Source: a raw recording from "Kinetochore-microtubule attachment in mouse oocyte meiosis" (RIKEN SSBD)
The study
The authors ask how the stability of attachments between kinetochores and spindle microtubules is controlled during meiosis I, looking at chromosome stretching, Aurora B/C kinase, PP2A-B56 phosphatase, BubR1 and Cdk1.

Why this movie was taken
It is one of a set of oocytes expressing mEGFP-BubR1, either wild type or a mutant (the archive names 3A). Which form this oocyte had is not recorded; the file name says "BubR1-CAD", which the record does not explain. Left: confocal fluorescence, maximum projection of 17 planes 1.5 µm apart, with mEGFP-BubR1 green and H2B-mCherry (chromosomes) magenta. Right: transmitted light, middle plane only. 65 frames about 15 min apart, 0 to 958.5 min; 15 are missing and black. The stage at the first frame is not recorded. 0.068 µm per pixel, field 30 µm. Depth is lost in the projection. Images are smoothed, gamma 0.8, with one fixed contrast per channel, so a weak channel may show mostly background; bleaching is uncorrected. Jumps of the whole field are probably the microscope re-centring on the chromosomes.

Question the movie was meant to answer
Where is this form of BubR1 during oocyte meiosis, and how do its signal and the chromosomes change over time, if at all?

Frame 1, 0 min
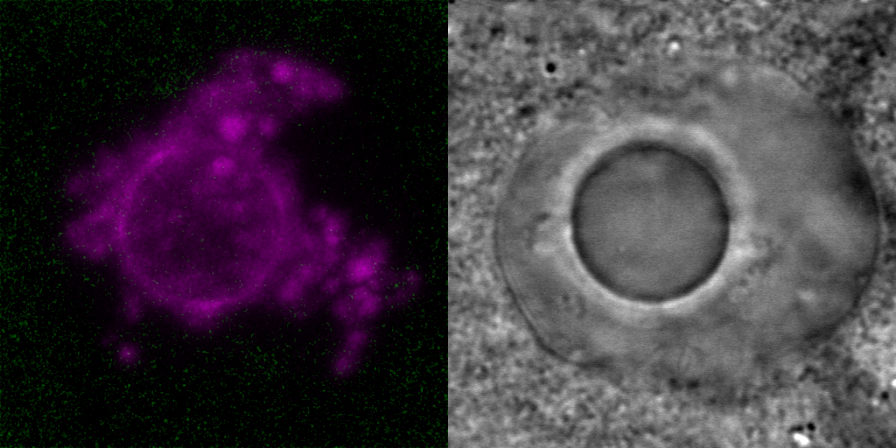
This mouse oocyte is still arrested in prophase I, with its large nucleus, the germinal vesicle, intact: in transmitted light a smooth envelope separates clear nucleoplasm from granular cytoplasm. Inside sits one dense, spherical nucleolus about 10 µm wide. H2B-mCherry shows chromatin wrapped around it as a rim, with irregular strands reaching into the nucleoplasm. This resembles the "surrounded nucleolus" arrangement, which in other work marks fully grown, transcriptionally quiet oocytes competent to mature. The brighter chromatin clumps are probably chromocentres, where pericentromeric heterochromatin clusters.

Normally, rising Cdk1 activity breaks down the envelope, the chromatin condenses into 20 bivalents, and a spindle assembles without centrosomes. Kinetochores capture microtubules over several hours, Aurora B/C destabilising attachments and PP2A-B56 opposing it. BubR1 links these controls: it recruits PP2A-B56 to kinetochores and, as part of the checkpoint, restrains the APC/C until attachment is adequate.

The movie asks where this form of mEGFP-BubR1 goes as that happens. For now it is weakly present in the cytoplasm and kept out of the nucleus: its channel is darkest in the nucleoplasm and rises outward past the envelope. No kinetochore foci are visible. While the envelope is closed, the protein probably cannot reach the chromosomes, so the absence of foci says little about whether kinetochores could recruit it.

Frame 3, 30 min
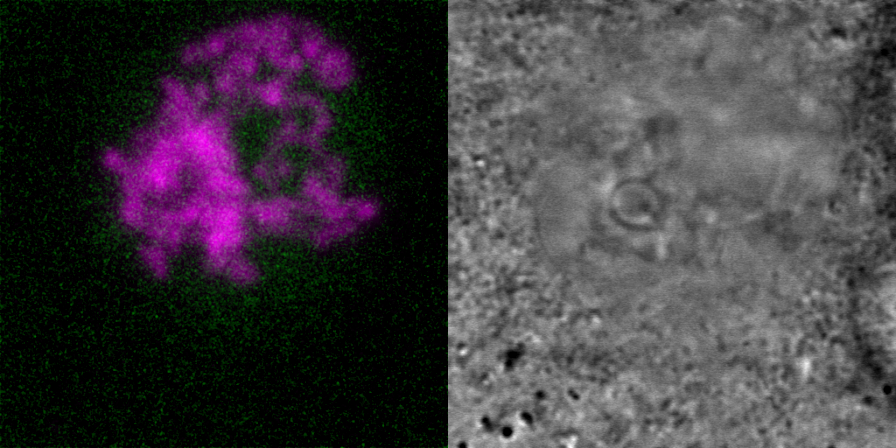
The oocyte has resumed meiosis: the germinal vesicle was still intact at 15 min, and by 30 min its sharp envelope and large nucleolus are gone. A smooth, poorly bounded region still excludes most cytoplasmic granules, and a ring about 3 µm wide may be a nucleolar remnant. Rising Cdk1 activity probably drove this by phosphorylating lamins, pore proteins and nucleolar components. H2B-mCherry chromatin has left its rim around the nucleolus and gathered into brighter, thicker strands and loops, as expected if condensin is compacting the bivalents. Individual bivalents are not yet resolvable.

mEGFP-BubR1, excluded from the nucleus at 0 and 15 min, now forms a haze around and between the chromosomes that is several times stronger than in the cytoplasm farther out. Envelope loss let it in, but mixing alone would only level it with the cytoplasm, so something in this region probably holds it, perhaps weak binding near chromatin or the lack of organelles there. Distinct kinetochore foci are still not visible, so recruitment there is unproven.

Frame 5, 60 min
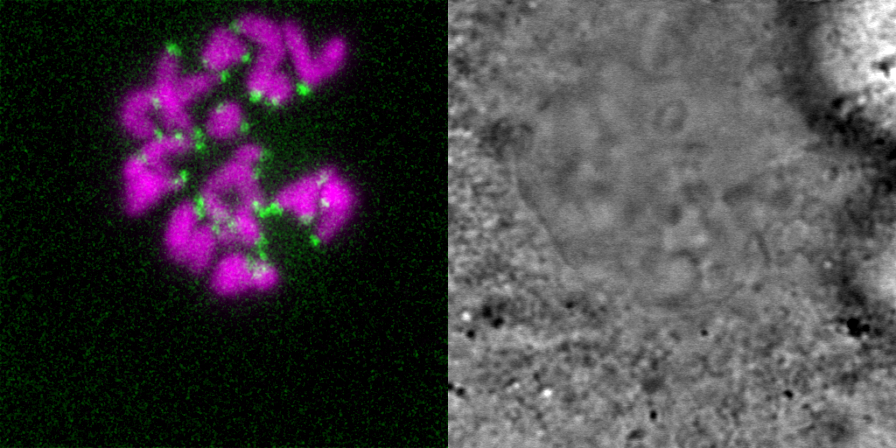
MEGFP-BubR1 has now loaded onto kinetochores, which settles the question left open at 30 min. Small foci first appear at 45 min and are brighter and more numerous by 60 min, many at chromosome ends, where mouse telocentric chromosomes carry their kinetochores. In other work, Mps1 phosphorylates KNL1 on kinetochores that lack stable microtubule attachments, and Bub3-bound Bub1 then brings in BubR1, so strong signal this early fits poorly attached kinetochores. It shows that this form can target kinetochores, not whether it recruits PP2A-B56.

The H2B-mCherry strands have meanwhile shortened into thick, smooth-edged bodies, some now separable as probable bivalents, consistent with continued condensation. By 60 min they form an open arc around a chromatin-poor centre, and many BubR1 foci sit on the inner side. Microtubules gathering there could orient kinetochores inward and push arms outward, but microtubules are unlabelled and the projection flattens depth. In transmitted light, the granule-poor former nuclear region persists.

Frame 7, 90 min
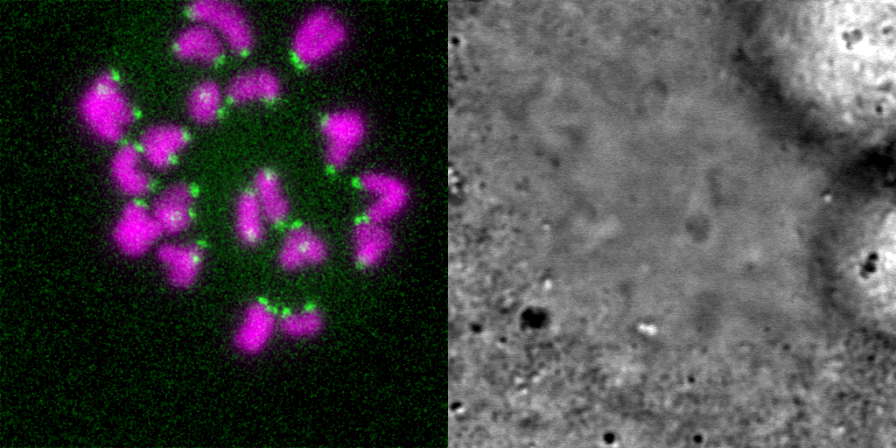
The bivalents have separated and spread outward, probably on the surface of an expanding ball of microtubules. The H2B-mCherry mass, about 16 by 19 µm at 60 min, now spans at least 22 by 24 µm, running off the field, and most of its compact bodies can be told apart as likely single bivalents. Those projected over the centre could lie above or below a hollow sphere.

Most mEGFP-BubR1 foci at the periphery face inward, often as pairs on one bivalent, with chromosome arms outside. This strengthens the earlier idea that microtubules orient kinetochores inward while pushing arms outward, as chromokinesins do in other work. Two central bivalents look elongated with foci near their ends, but their tilt is unknown, so this is not evidence of biorientation.

BubR1 remains on kinetochores throughout, consistent with attachments still absent, lateral or unstable. Its diffuse haze stays higher among the chromosomes than in the cytoplasm beyond, perhaps marking the forming spindle region, where transmitted light still shows few granules.

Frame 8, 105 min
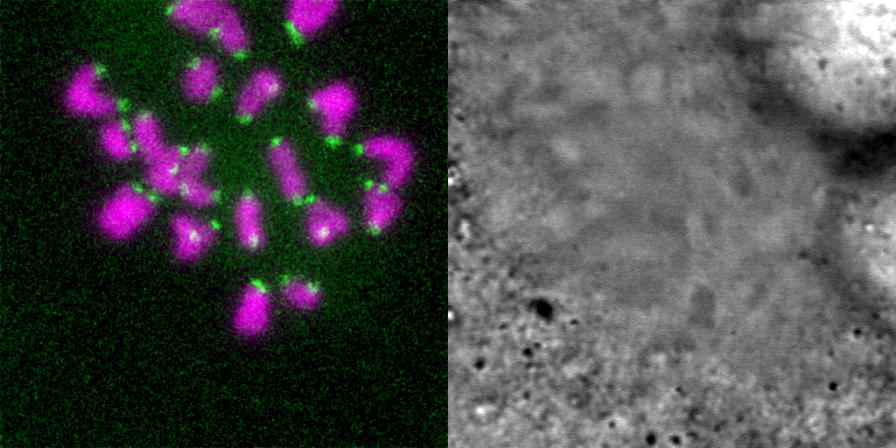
The bivalents are being turned and slid around individually, probably by motors and mainly lateral microtubule contacts, while the ball itself grows little: the chromosomes span about 23 µm across, against 22 µm before. The two central bivalents that lay side by side have moved apart by roughly 2 µm. Near the upper part of the ball, a bivalent whose two mEGFP-BubR1 foci both faced inward now appears to have one at its inner end and one near its outer end. On the left, several bivalents now overlap in projection, so they cannot be followed individually.

A few bivalents therefore show BubR1 foci at opposite ends, but the central one measures about 4 µm between foci, little longer than before, so changing tilt could explain it and stretching by opposed pulling is not shown. Many peripheral bivalents still have both foci facing inward. BubR1 remains clear on both kinds, which fits kinetochores still lacking stable end-on attachment. In other work on mouse oocytes, such attachments become common only hours later.

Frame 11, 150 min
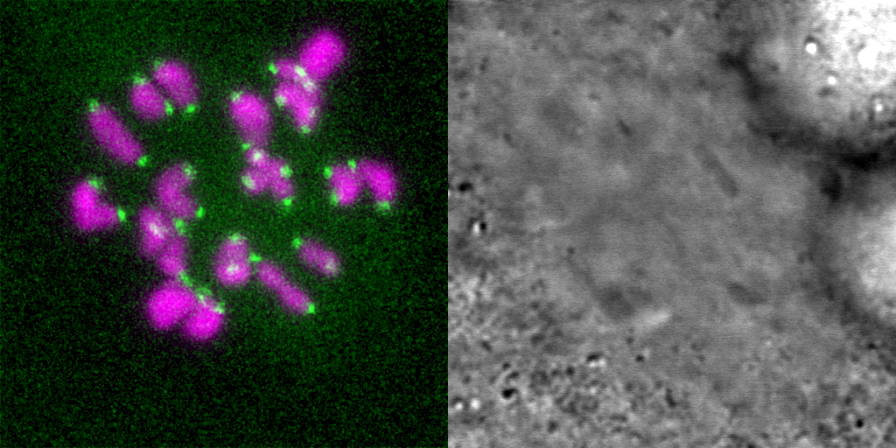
The oocyte is moving from a ball with kinetochores mostly facing inward towards bivalents whose two kinetochores are drawn apart. At 120 min several peripheral bivalents still point both mEGFP-BubR1 foci inward; by 150 min fewer do, and more carry foci at opposite ends or splayed on the two tips of a V. Two elongated bivalents now measure about 5 µm between foci, against about 4 µm for the central one at 105 min. Pulling could explain this, but tilt and uncertain identity mean stretching is not established.

These two and several others lie along a roughly shared axis, perhaps an early sign that the microtubule ball is becoming bipolar; in other work this happens around this time. The H2B-mCherry group has stopped expanding, at about 22 by 21 µm, around an open centre, and no metaphase plate has formed.

BubR1 stays bright even on foci at opposite ends, so that arrangement alone does not displace this form. Such kinetochores probably still hold lateral or unstable attachments.

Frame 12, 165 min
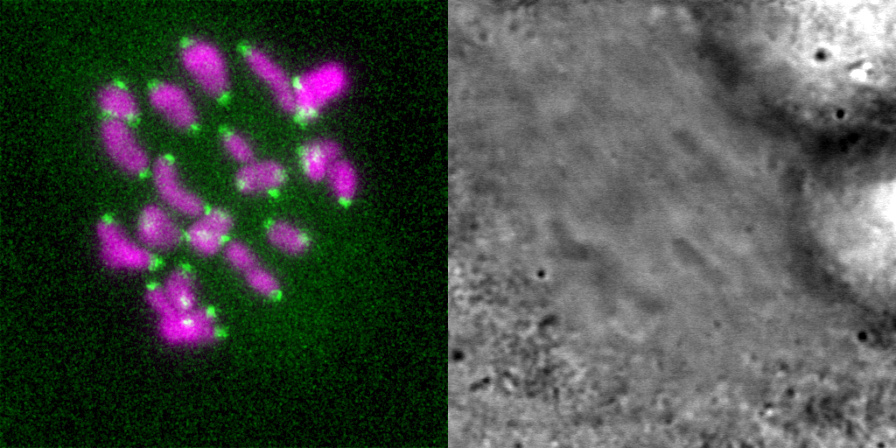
The microtubule ball is probably becoming a bipolar spindle: at 150 min only some bivalents shared an axis, but now at least seven lie roughly parallel, with mEGFP-BubR1 foci at opposite ends. Neighbours turning together in 15 min suggest a common set of microtubules rather than individual movements. The H2B-mCherry group has shortened along this axis, from about 20 to 18 µm, while staying about 22 µm across it. This may be the start of congression, although a tilt of the whole spindle could also contribute. Bivalents remain scattered along the axis, with no plate yet. One central bivalent lies crosswise, and another at the left edge is still bent with its kinetochores splayed.

The longest clearly separated bivalents still measure about 5 µm, so alignment has outpaced any detectable further stretching. BubR1 remains clear on both ends of most aligned bivalents. Homologous kinetochores probably face opposite poles now, but this form of BubR1 has not visibly left them, which fits attachments that are still immature.

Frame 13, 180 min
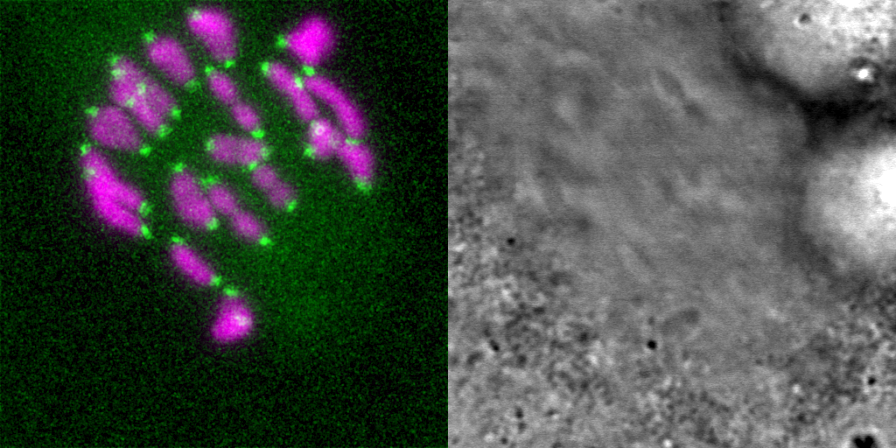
The kinetochores are now mostly turned toward opposite poles, while congression has hardly begun. About a dozen bivalents lie roughly parallel, against at least seven at 165 min, including two side by side at the left edge with mEGFP-BubR1 foci at both ends. This strengthens the case for a bipolar microtubule array. Turning is not complete: one central bivalent stays crosswise, the compact one at the upper right still has both foci facing inward, and another lies apart at the lower edge.

The H2B-mCherry group spans about 19.5 µm along the shared axis, slightly more than at 165 min, so the shortening noted then has reversed and is weak evidence for congression.

The longest clear bivalents measure about 5.5 µm between foci, only slightly above 5 µm and within what tilt could produce. BubR1 remains on both ends, so this form persists despite probable opposite-pole orientation, as expected if attachments are still immature or tension is low.

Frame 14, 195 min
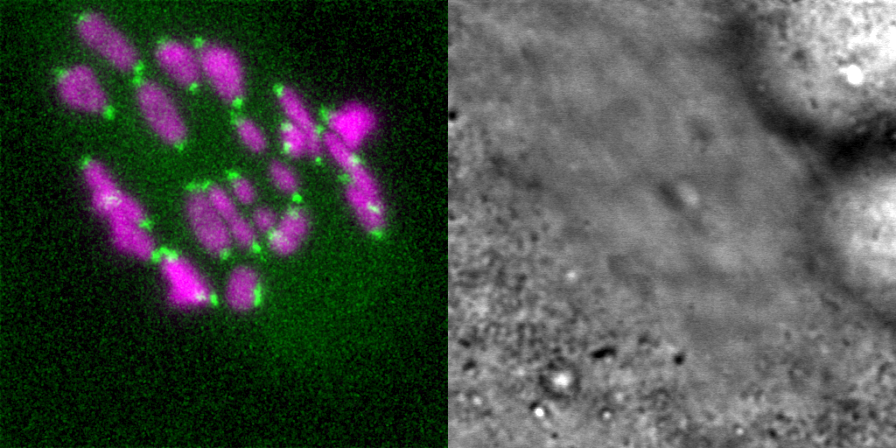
Pulling forces now appear to be drawing some homologues apart, the first fairly good sign of stretching here. A central bivalent whose two lobes touched at 180 min now shows a gap in H2B-mCherry between them, and its mEGFP-BubR1 foci lie nearly 7 µm apart, against about 5.4 µm. Chiasmata probably still link the lobes, although tilt or mistaken identity could mislead. Several other clear bivalents remain near 5 µm, so any stretching is uneven.

The chromosome group has also lengthened along the shared axis, from about 19 to 23 µm, while staying about 19 µm across. The microtubule ball is probably elongating into a bipolar spindle faster than congression gathers the chromosomes, and there is still no plate. A few bivalents, including the compact one at the upper right and a bent one lower down, still have both kinetochores facing inward or sideways.

BubR1 stays clear at both ends of the apparently stretched bivalent, so this much pulling has not removed it.

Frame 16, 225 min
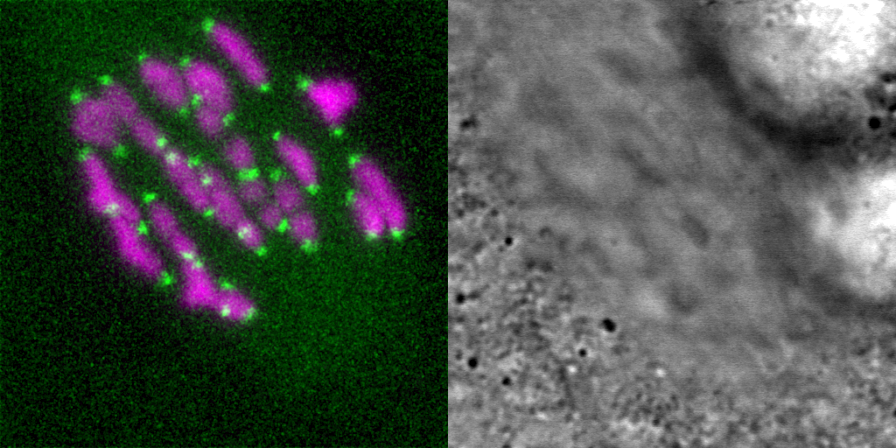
Opposed pulling is bringing the remaining bivalents into line with the probable bipolar spindle, though congression still lags. Nearly all clearly resolved bivalents now share one axis, with mEGFP-BubR1 foci at opposite ends. The compact bivalent at the upper right, probably the one whose kinetochores both faced inward, now carries them on two corners about 4 µm apart along that axis, with its chromatin bulging outward. One kinetochore has probably been captured from each side.

The chromosome group has shortened along the axis from about 23 to just over 20 µm, while staying about 19.5 µm across. That length has fluctuated before, and bivalents still lie staggered without a plate.

Stretching remains uneven: most clear bivalents span 4 to 6 µm. The two-lobed one that reached nearly 7 µm cannot be followed confidently, but a likely match spans about 6 µm, so that pull has not clearly increased.

BubR1 remains clear on these kinetochores, so neither opposite-pole orientation nor this tension has visibly removed it.

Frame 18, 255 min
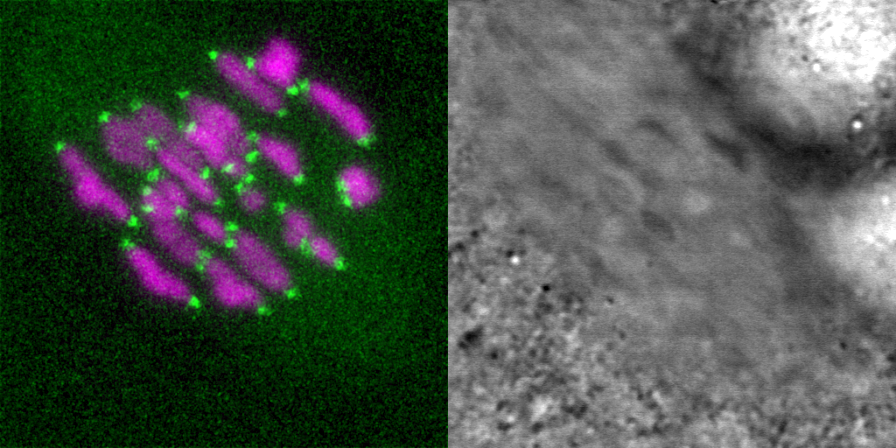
Most bivalents hold their opposite-pole orientation, but one appears to lose it, so attachments can probably still be released. Two bivalents lay side by side at the group's right edge at 225 min, then slid past each other until nearly end to end. The longer one kept its mEGFP-BubR1 foci about 5.7 µm apart. Between 240 and 255 min the shorter one became compact, its foci going from about 3 µm to just over 1 µm apart, both now facing inward with chromatin bulging outward. Aurora B/C-dependent detachment could explain this, though rotation in depth could too. It qualifies the 225 min picture of steady alignment.

The common axis has turned by roughly 10°, probably as the whole spindle rotates. The group still spans about 20 µm along it, with no plate. A bivalent at the left edge reaches about 7 µm, yet other clear ones remain near 5 to 6 µm, so stretching is still uneven.

BubR1 stays bright on both the stretched and the compact bivalents.

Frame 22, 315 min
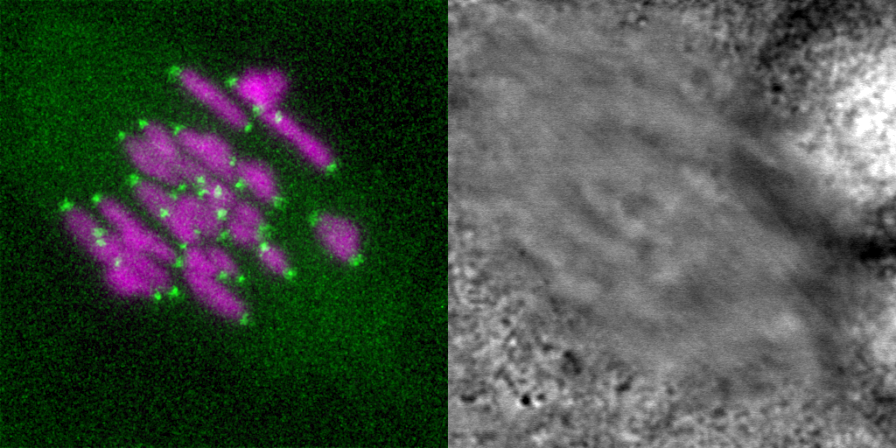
Congression is now becoming visible. Leaving out the outlying compact bivalent at the right, the chromosome group holds near 18 to 19 µm along the shared axis until 285 min, then shortens to about 15 µm by 315 min. This exceeds most earlier fluctuations, though tilt could contribute. Bivalents are still staggered, so this is a loose belt and not yet a plate.

The outlying bivalent, if it is the same one throughout, has regained opposite-pole orientation. By 285 min its mEGFP-BubR1 foci lie at opposite ends, and at 315 min they are about 4 µm apart, against just over 1 µm at 255 min. Release and recapture could explain this, as could turning in depth and back. It remains well outside the group, so orientation is not enough for alignment.

A slender bivalent at the top holds near 6 µm between foci, showing no clear further stretching. BubR1 remains on most resolved kinetochores, with no convincing overall loss as congression begins.

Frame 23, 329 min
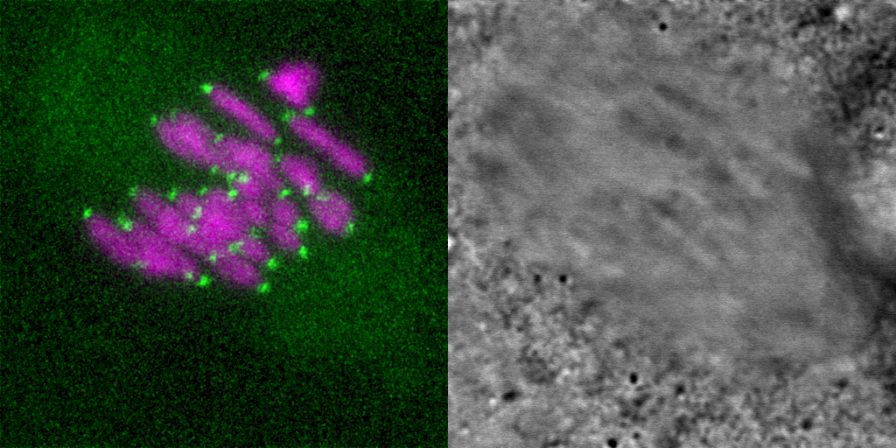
The last clear outlier has congressed. The bivalent that lay beyond the group's right edge at 315 min, if followed correctly, moved about 3 µm toward the spindle's middle along the shared axis, measured against its neighbours, and now sits at the group's edge. This motion supports opposed microtubule attachments, though motors sliding it along the spindle could also have carried it. With it included, the group shortens from about 17.5 to 15 µm; without it, the belt was already near 15 µm. Bivalents remain staggered, so there is still no tight plate.

The compact bivalent at the top now shows mEGFP-BubR1 foci just under 4 µm apart along the axis, with chromatin bulging outward, so its kinetochores probably face opposite poles.

BubR1 persists on the congressed bivalent and most others, so alignment has not displaced this form. Its diffuse haze is stronger beyond both ends of the belt than at its lower side, probably marking the two spindle halves.

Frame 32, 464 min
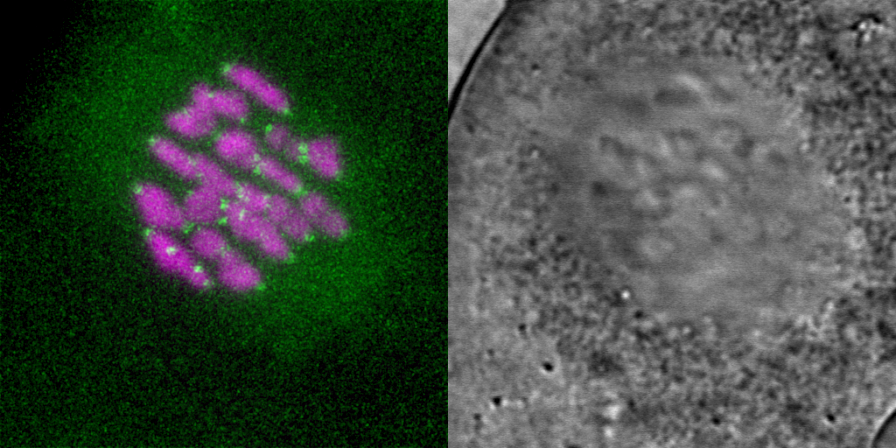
MEGFP-BubR1 begins to decline on kinetochores as the chromosomes tighten into a belt, and later the whole spindle probably tilts. The belt narrows from about 15 to 13.5 µm along the axis by 359 min, transiently widens as a slender bivalent protrudes at 374 min, then narrows to about 12 µm by 389 min, when another spans over 7 µm. By 464 min clear bivalents look shorter, mostly 3.5 to 5 µm, and more widely spaced, while the granule-poor region becomes rounder. Tilt toward the viewer explains all three; reduced tension is possible, but not shown. The oocyte edge enters near one end of the axis and now lies about 10 µm from the nearest bivalent. In other work, actin drives such migration, although oocyte rotation could contribute.

The brightest BubR1 foci lose roughly 15 to 20% between 344 and 404 min and over a quarter by 464 min. H2B-mCherry holds steady and the BubR1 haze rises, so bleaching or overall dimming is a poor explanation. The fall starts while the bivalents still lie well in plane, so tilt cannot account for its beginning. Partial release as attachments mature is plausible, though overlap in the crowded belt adds uncertainty. Foci persist on most kinetochores, including a pair facing inward at one outer bivalent. There is no anaphase.

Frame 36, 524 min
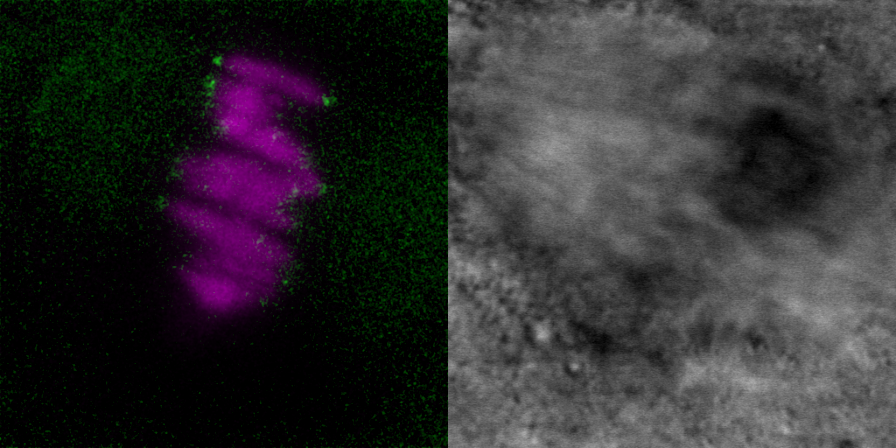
The bivalents have formed an approximate metaphase plate, which comes into view as the spindle, or more likely the whole oocyte, rolls. By 479 to 494 min the probable spindle points nearly at the viewer, and about 20 separate H2B-mCherry bodies spread across a disc 15 to 16 µm wide, matching the expected 20 intact bivalents. One at the rim is V-shaped, so its attachments may be unusual. By 524 min the disc is nearly edge-on: about 17 µm tall, roughly one bivalent thick and still slightly staggered. No homologues have visibly separated.

The shorter bivalents at 464 min are now best explained by tilt, because the top one spans nearly 8 µm between mEGFP-BubR1 foci, the clearest sign yet of opposed pulling. The cortical approach inferred then may also have been rolling, as the oocyte edge is no longer near.

Foci look crisper at 509 min, at bivalent ends seen from the side, but they are no brighter than at 479 to 494 min and dimmer than at 464 min, so the earlier decline has not visibly reversed; H2B-mCherry has itself started to dim. At 524 min both markers and the haze dim together, probably optically, so kinetochore levels cannot be compared. BubR1 still marks both ends of the stretched bivalent.

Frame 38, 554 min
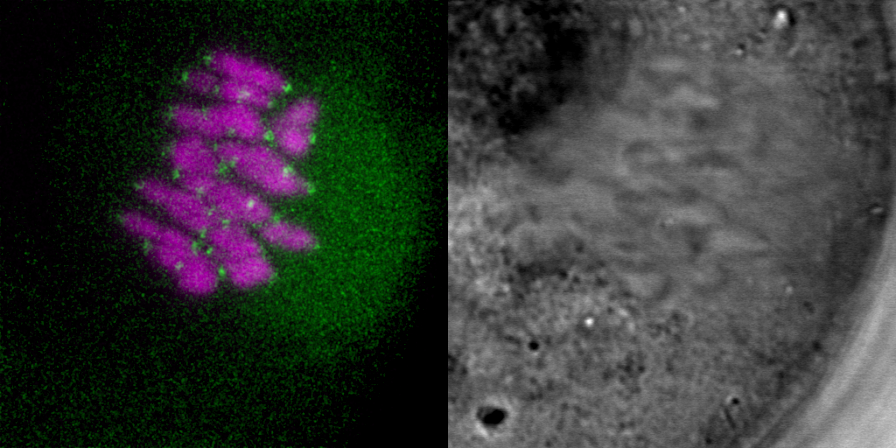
The spindle is probably tilting again while its bivalents stay joined. The plate, nearly edge-on at 524 min, opens by 554 min into two staggered rows, and the H2B-mCherry belt widens from about 10 to 13 µm along the axis. The top bivalent shortens from nearly 8 to about 5.5 µm between foci. Foreshortening explains this better than congression being undone or tension lost. One compact bivalent at the cortex-facing side now lies crosswise, so its attachments are uncertain. No homologues have clearly parted.

The oocyte edge is visible again, roughly 8 µm from the nearest bivalents, so a spindle already near the cortex is plausible despite my doubt at 524 min; rolling and migration remain inseparable.

Both markers have brightened together, supporting an optical cause for the dimming at 524 min. mEGFP-BubR1 foci again mark many bivalent ends, so this form has not left kinetochores after plate formation. Its haze is much stronger in the granule-poor spindle half facing the cortex, probably partly because tilt brings that half into better view.

